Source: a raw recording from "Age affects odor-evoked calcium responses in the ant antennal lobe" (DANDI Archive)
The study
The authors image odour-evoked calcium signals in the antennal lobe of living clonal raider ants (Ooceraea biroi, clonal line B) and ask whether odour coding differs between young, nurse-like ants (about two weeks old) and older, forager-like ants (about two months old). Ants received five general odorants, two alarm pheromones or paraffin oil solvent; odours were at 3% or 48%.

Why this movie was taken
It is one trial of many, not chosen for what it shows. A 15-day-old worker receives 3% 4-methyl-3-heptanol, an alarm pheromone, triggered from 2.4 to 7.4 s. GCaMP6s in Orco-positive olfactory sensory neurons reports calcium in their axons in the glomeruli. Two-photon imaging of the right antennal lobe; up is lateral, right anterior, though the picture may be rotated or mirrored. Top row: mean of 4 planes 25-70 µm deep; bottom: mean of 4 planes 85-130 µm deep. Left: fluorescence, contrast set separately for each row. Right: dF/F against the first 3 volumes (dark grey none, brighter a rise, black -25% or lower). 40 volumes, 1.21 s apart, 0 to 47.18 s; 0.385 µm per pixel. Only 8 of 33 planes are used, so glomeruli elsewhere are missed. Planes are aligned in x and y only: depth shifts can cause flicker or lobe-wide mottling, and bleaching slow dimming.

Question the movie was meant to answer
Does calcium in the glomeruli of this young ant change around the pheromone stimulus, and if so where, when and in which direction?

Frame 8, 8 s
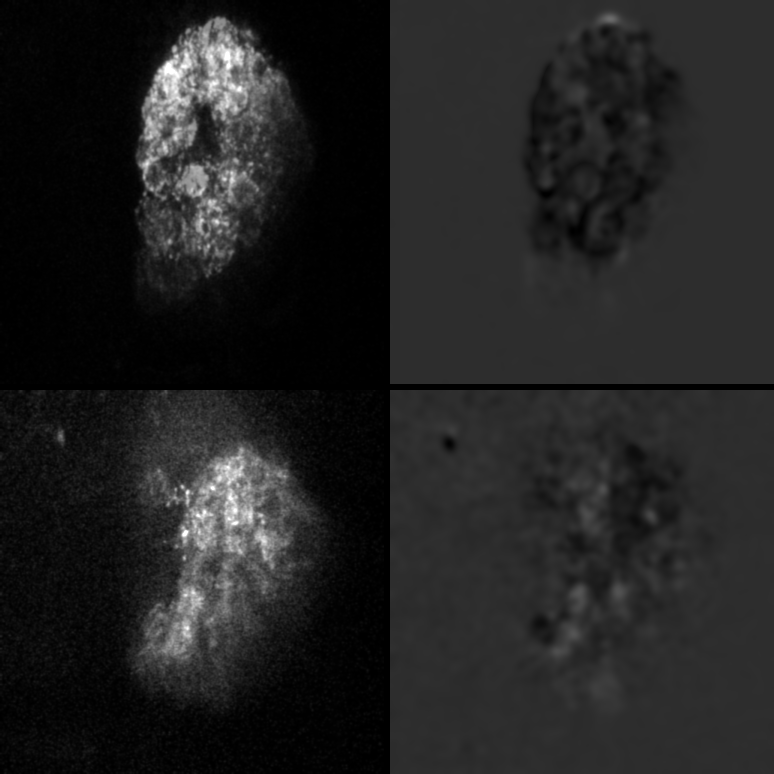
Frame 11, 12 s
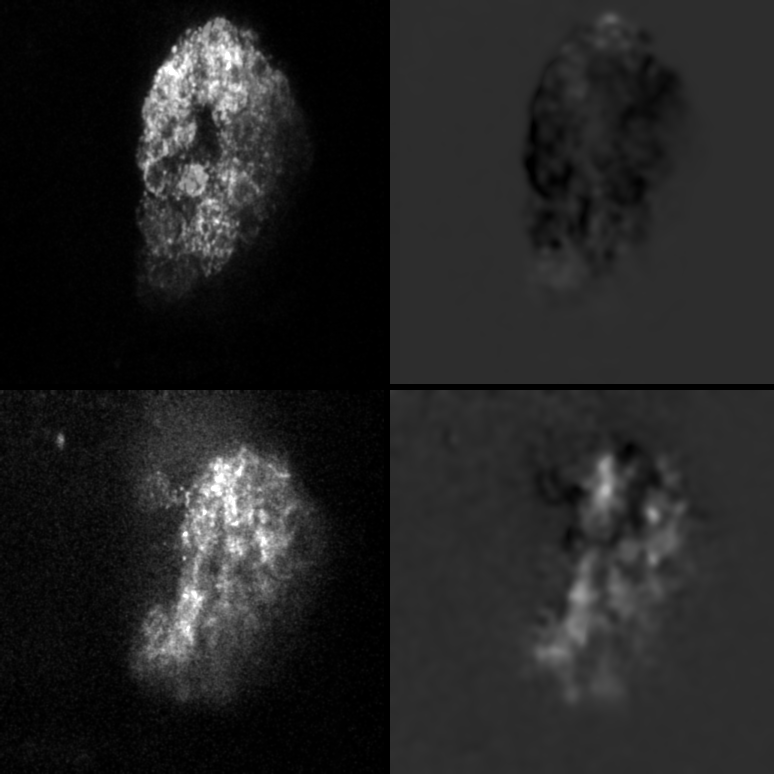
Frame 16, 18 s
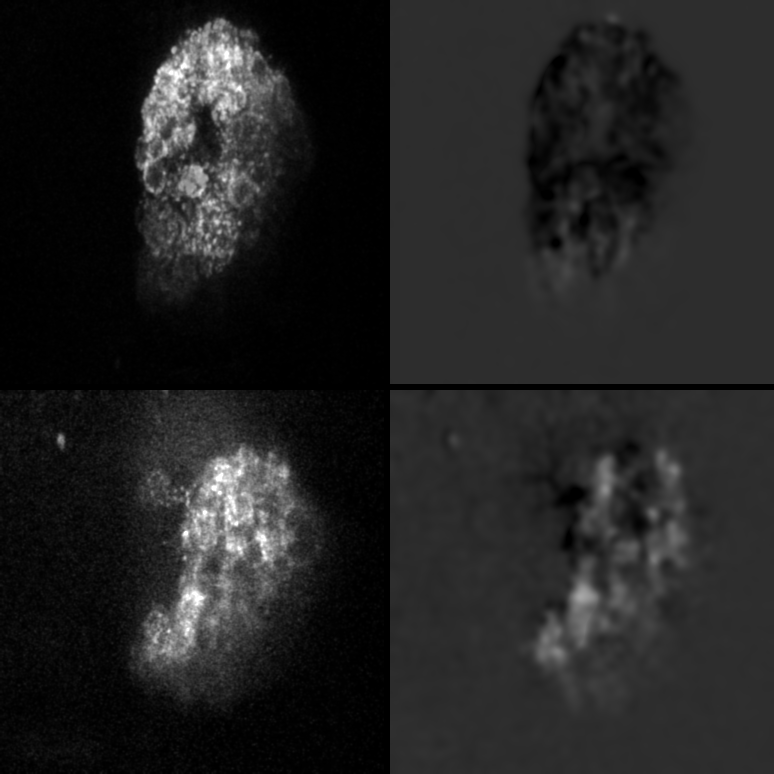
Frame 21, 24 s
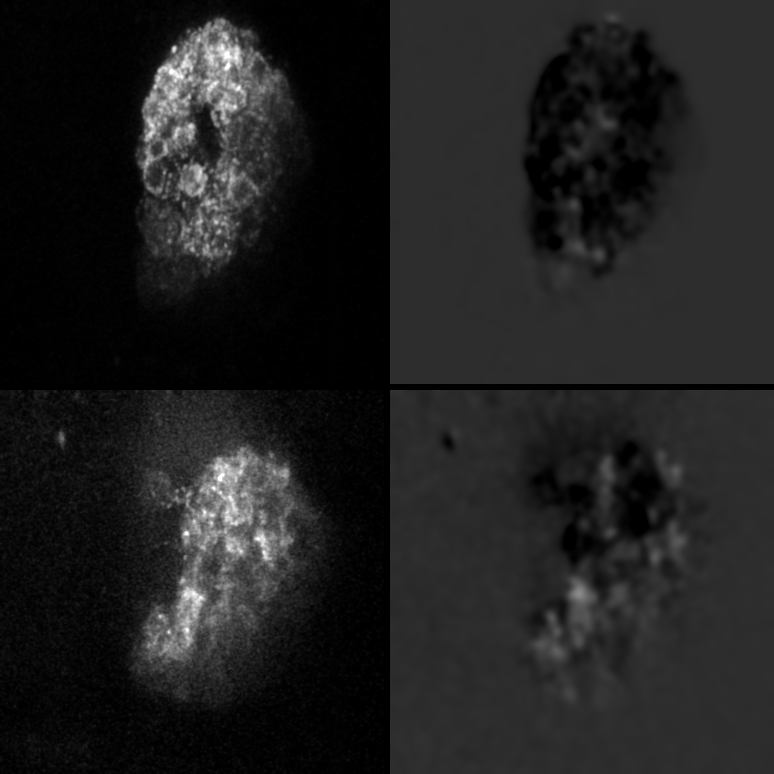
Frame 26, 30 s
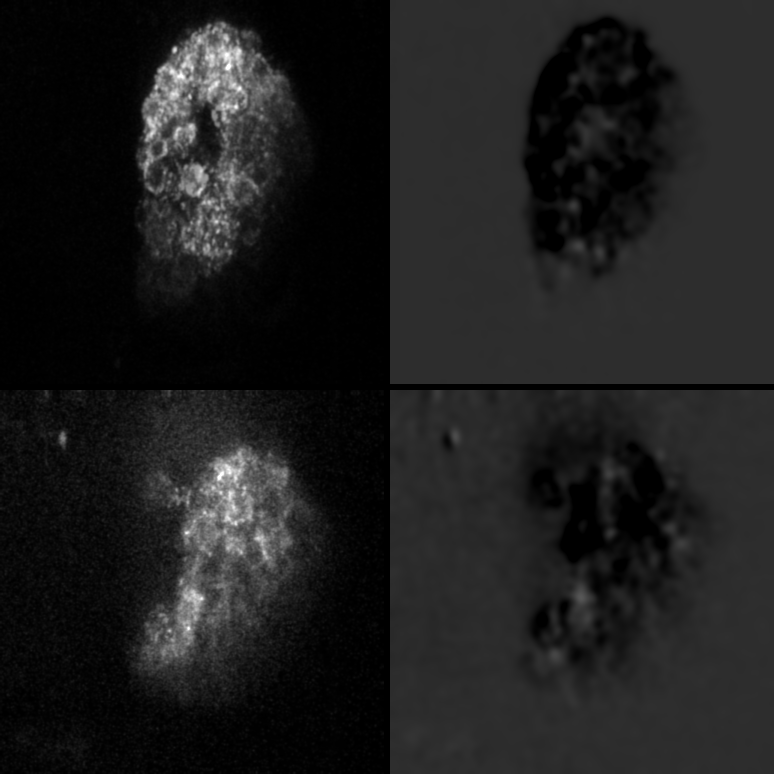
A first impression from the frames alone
A glomerulus with very low resting signal gives the cleanest pheromone-linked rise and outlasts the odour by about 20 s. Seen: it appears from about 7 s, roughly doubles by 12 s, loses more than half its gain by 18 s, and matches its dimming surroundings by 29 s. The earlier notes report a rise at the same place in a second trial with this odour but not with solvent. Known: earlier imaging in this species described sparse alarm-pheromone responses in stereotyped glomeruli. Inference: this could be one of those glomeruli. Its low resting signal may mean few labelled axons or little resting calcium, which would give a narrow, high-gain channel that is easy to miss in raw fluorescence. Lingering odour or prolonged receptor-neuron firing could explain the long tail.

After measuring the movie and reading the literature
Dim edge patch responds to ant alarm pheromone
In four of four pheromone trials from three young ants, a small patch at the edge of the smell centre brightened, but not in the one solvent trial; it is probably one of the alarm-responsive units already described, and how long it stays bright is uncertain.

Limits come first. The movie shows 8 of 33 planes, averaged in fours and aligned only in x and y. One solvent movie was available. Depth could not be fitted to a reference stack, glomeruli could not be matched to landmarks, and odour at the antenna was not measured.

A dim patch at the medial edge of the deep planes does brighten. It rests at about one sixth of the lobe mean, leaves baseline at 7.3 s while the lobe is slightly dimming, and peaks at +0.75 at 12 s. A region taken from the same ant's second trial and moved here without re-choosing gives +0.57, and -0.13 in the solvent movie.

Counting: with the region placed on the visible patch, 4 of 4 trials with this odour from three young ants rise (+0.56, +1.08, +0.42, +0.80), and 0 of 1 solvent. With the transferred region, one of the two other ants repeats (+0.55) and one does not (+0.08). Position across ants is therefore approximate. A weaker patch occurs with isopropanol in one old ant, but its identity is unproven.

Several measurements cut against a strong reading. A different margin patch is larger in this movie. A lobe-component regression fitted to all frames reduces the frames 9-13 rise to 0.03-0.22 here and 0.04-0.12 in the second trial, although it also removes real shared responses; fitted outside the response window, it leaves 0.45-0.77 and 0.25-0.73. In solvent, another medial area brightens at frames 4-8, and a margin spot reaches 0.53 later. Depth movement probably changes the amplitude, but the local onset and the solvent contrast make it unlikely as the only cause.

The duration is less secure than the rise. Simple division by the lobe gives half-decay at 18 s here and 22-24 s in the other responding movies, and an excess to about 28 s. The regression leaves 0.13-0.17 at frames 19-24, or about zero with the conservative fit. So "outlasts by about 20 s" is seen after simple correction and is not robust to stricter correction. Its cause is untested.

The low-resting, high-gain channel is not supported, since resting ratios range from 0.17 to 0.55 in the odour trials.

The source paper already describes sparse, reliable alarm-responsive glomeruli in this dataset, measured at frames 9-14 and through frame 40. Drosophila receptor axons also show prolonged calcium. What remains is an ordinary low-concentration example, not a new glomerulus.

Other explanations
1. Depth shift as the sole cause, about 15%. For: only x-y alignment, mottling, lobe bump at 12-20 s, patch-lobe frame-to-frame correlation 0.44, all-frame regression removes much of frames 9-13. Against: local onset at frames 6-8 while the far lobe is flat or falling in the four same-odour trials; repeat in the steadier second trial; flat in solvent. A stimulus-linked brain movement is not excluded.
2. Averaging and excerpting. The panel averages 4 planes 15 um apart out of 33 and smooths them, so a small depth change, partial volume or neighbours outside the plane can change the size, apparent dimness and time course. It could produce part of the rise; it does not readily explain odour against solvent.
3. Low-baseline ratio inflation. For: base 57 raw units against 330. Against: a compact rise also appears in absolute difference images. Affects gain, not presence.
4. Broad odour tuning, about 40%. For: isopropanol patch. Against: different ant, age, concentration; large registration shift (-44, 20 px), so homology is unproven.
5. Tail: lingering odour, slow sensor decay, continued firing, or residual depth change. Not separable. Bleaching alone would not create the rise, but it and drift shape the late part.

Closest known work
PMC11265976 (opened): nearest. Same dataset, odour and kind of response. Left as new: only this 3% single-patch time course and its dim resting signal, neither shown to be a separate biological finding.
PMC5960692 (opened, passages): Drosophila receptor-neuron axon calcium can outlast an odour; differs in species and odours, and there odour pulses were checked with a photoionisation detector.
PMC13733831 (opened, no match for the terms searched).
PMC2841603 (not opened): odour-evoked calcium imaging in Camponotus fellah.
PMC9941220 (not opened): alarm pheromone of this species.
Hart et al. 2023, which named PGb and PGa, was not available and was not read.

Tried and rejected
Raw dF/F alone (bleaching and depth). Dim-margin normalisation, which leaves a false plateau in the main movie. A fixed xy position across ants, which gives +0.04 in one other ant, +0.51 in the other and +0.08 for isopropanol. Automatic margin maxima as the patch, since the main movie's maximum is another patch. Whole-frame regression as a definitive correction, because lobe components also contain odour responses.

